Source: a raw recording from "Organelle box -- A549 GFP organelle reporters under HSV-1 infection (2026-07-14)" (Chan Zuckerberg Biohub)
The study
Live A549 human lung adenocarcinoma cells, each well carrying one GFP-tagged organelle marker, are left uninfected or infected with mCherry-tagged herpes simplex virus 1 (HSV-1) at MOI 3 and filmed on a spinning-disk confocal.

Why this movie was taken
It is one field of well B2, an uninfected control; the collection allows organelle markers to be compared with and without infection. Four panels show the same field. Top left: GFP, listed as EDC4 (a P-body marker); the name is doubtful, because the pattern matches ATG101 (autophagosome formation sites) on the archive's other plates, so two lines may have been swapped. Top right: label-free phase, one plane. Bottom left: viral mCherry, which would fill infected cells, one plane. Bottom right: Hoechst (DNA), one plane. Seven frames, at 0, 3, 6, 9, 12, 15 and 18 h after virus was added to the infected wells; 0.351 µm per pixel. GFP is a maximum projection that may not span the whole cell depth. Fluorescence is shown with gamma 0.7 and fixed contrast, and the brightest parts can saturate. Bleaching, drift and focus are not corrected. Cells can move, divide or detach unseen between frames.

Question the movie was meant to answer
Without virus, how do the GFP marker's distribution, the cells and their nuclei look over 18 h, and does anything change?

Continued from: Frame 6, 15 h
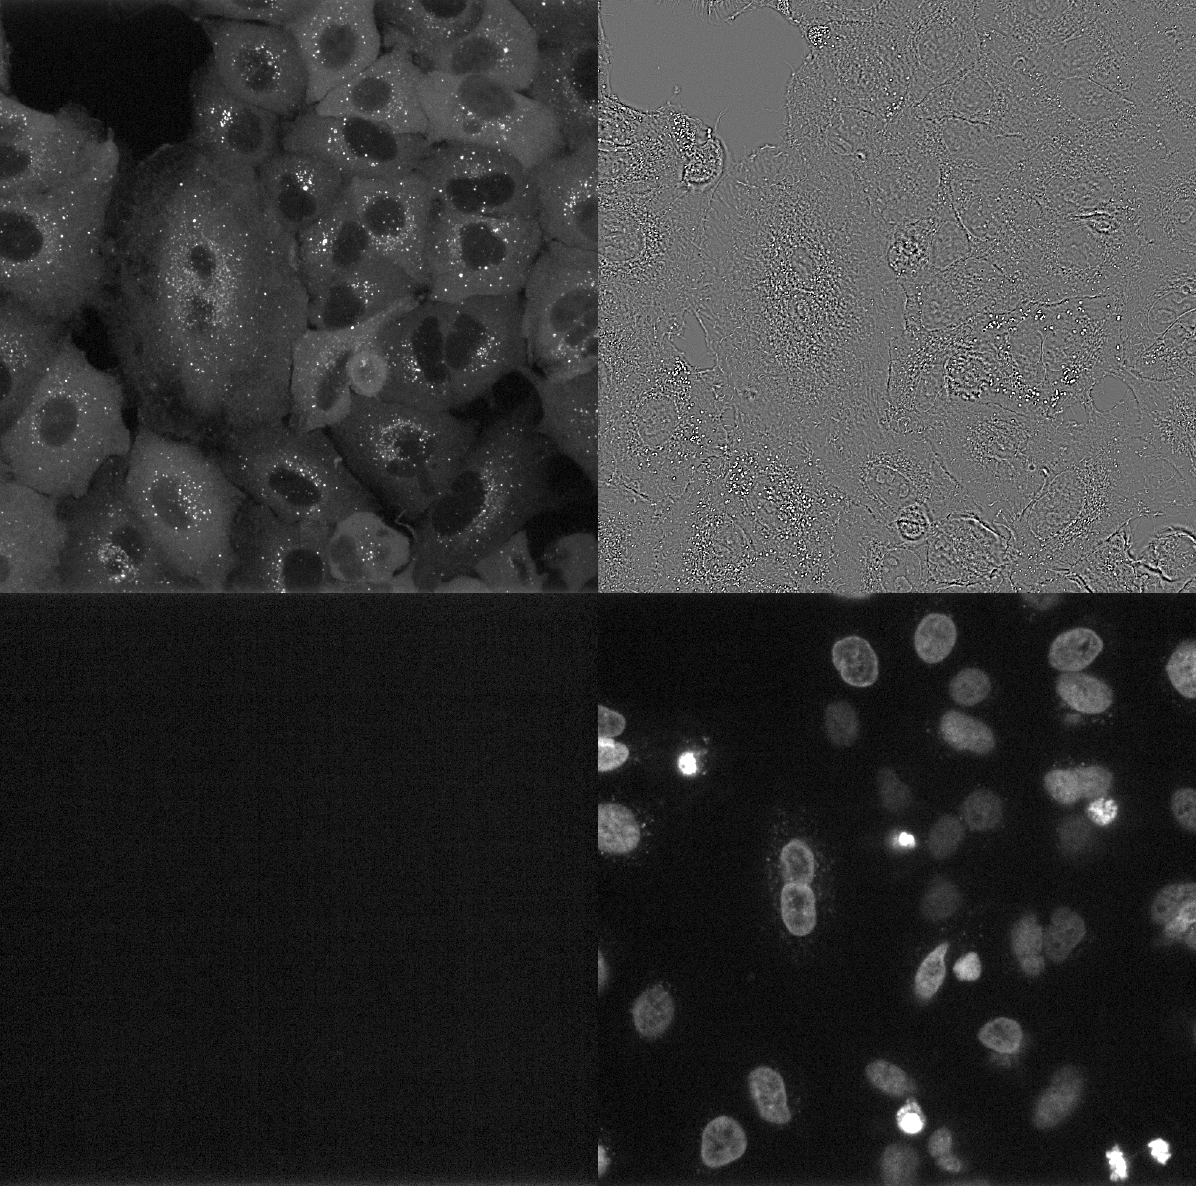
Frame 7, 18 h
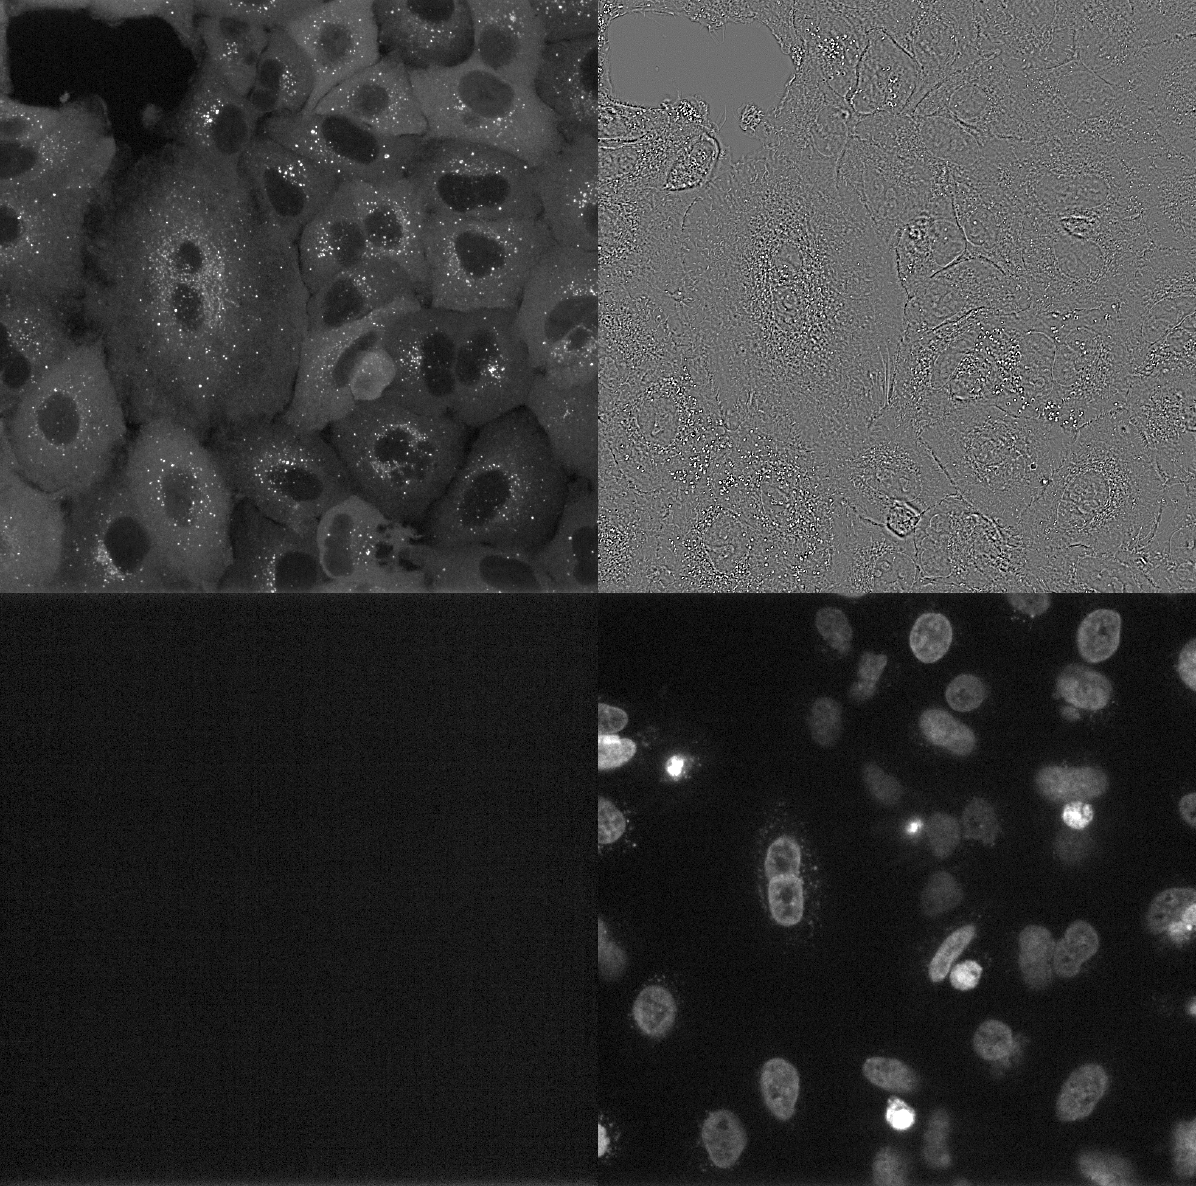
The uninfected culture is still dividing and closing its gaps; only about 4% of the field is now uncovered. At the lower right, the two condensed DNA masses have been replaced by smooth, dimmer nuclei in flat cells, which supports sisters leaving mitosis: their chromatin opened and they respread within 3 h, closing the gaps around them. Above the giant cell, a cell with one oval nucleus has given way to two adjoining cells with smaller nuclei, one still lobed, so it too probably divided.

The rounded cell near the bottom has stretched out with a ragged edge pierced by dark holes, perhaps from spreading, membrane tearing or GFP-excluding vacuoles; one frame cannot tell. The formerly blebbing cell is still a compact, GFP-containing body with dense DNA beside a living neighbour, so it has not been cleared.

The giant cell is still binucleate, and viral mCherry is absent throughout. Over 18 h the marker has kept its cytosolic pool and mostly juxtanuclear puncta despite division and death, while its cytosolic signal ended about 10–25% below its starting level in the giant and upper cells, which bleaching could explain. Those changes alone should not be attributed to virus. The marker's identity remains unsettled.

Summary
Without virus, these A549 cells spread and divided into a nearly continuous sheet while a few died. From 0 to 18 h, visible nuclei rose from roughly 27 to 38, partly through immigration, and uncovered area fell from about 31% to 4%. Divisions fell between frames and were inferred from one nucleus becoming two smaller ones (by 3, 9, 12 and 18 h). Two condensed DNA masses at 15 h were probably late-mitotic sisters, giving way to smooth nuclei in flat cells by 18 h.

The GFP marker kept a cytosolic pool, largely excluded from nuclei, with puncta mostly beside them. Probable daughters had puncta in their first interphase frame, so assemblies were inherited or rebuilt within 3 h.

One compact cell, probably dying, blebbed at 3–6 h, was smooth at 9 h, blebbed again at 12 h and persisted as a smooth body to 18 h, retaining GFP. Another, at the left margin, lost its bright GFP between 6 and 9 h. The giant cell stayed binucleate, and viral mCherry never appeared.

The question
The movie answers this partly. The cells and nuclei change: they divide, spread and occasionally die (compare 0, 9 and 18 h, with 15 h for condensed chromatin), but most nuclei keep ordinary interphase texture. The marker's overall pattern, cytosolic with juxtanuclear puncta, is stable in every frame, although clusters move and cells differ in brightness. No culture-wide dispersal or nuclear entry appears. Cytosolic GFP in the giant and upper cells rose about a fifth at 3 h and ended 10–25% below its start. A second field of this well shares the early rise, but a field of another uninfected well only declines, so focus and bleaching are likelier than biology.

Two other uninfected fields also fill in. In one infected field, mCherry is visible in some cells by 6 h, cells retract and round, uncovered area rises from about 20% to 60%, and by 12 h many nuclei have rim-like Hoechst. Those changes exceed this baseline. The 3 h spacing hides mitosis itself, and nothing here decides between EDC4 and ATG101.

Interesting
1. The giant cell's puncta lie mostly to one side of its nuclei at 0 h and ring them by 15–18 h, their centre shifting by about 4 µm relative to the nuclei. Cytoplasmic Hoechst specks also come to surround the nuclei. Organelles may be repositioning around microtubule organising centres. The rearrangement is clear, the cause speculative; label centrosomes and test with nocodazole.

2. Two nuclei beside the persistent compact body stay abutting from 6 to 18 h, with puncta on their outer sides, while the dim pair separates. They looked like a new division at 6 h, but a second nucleus was already partly hidden at 0 and 3 h, so this is probably an older binucleate cell. A thin line between the nuclei in phase at 15–18 h could be a cell border or a nuclear edge. Confidence is moderate; use a membrane dye and z-stacks.

3. The two compact bodies differ: one loses bright GFP by 9 h though its outline remains in phase, while the other blebs twice and retains GFP to 18 h. The first may have lost membrane integrity or been engulfed; the second may be dying slowly or stalled in mitosis, given its irregular condensed chromatin at 0 h. The difference is clear, the mechanism unknown; combine a membrane-impermeant DNA dye, a caspase reporter and z-stacks.

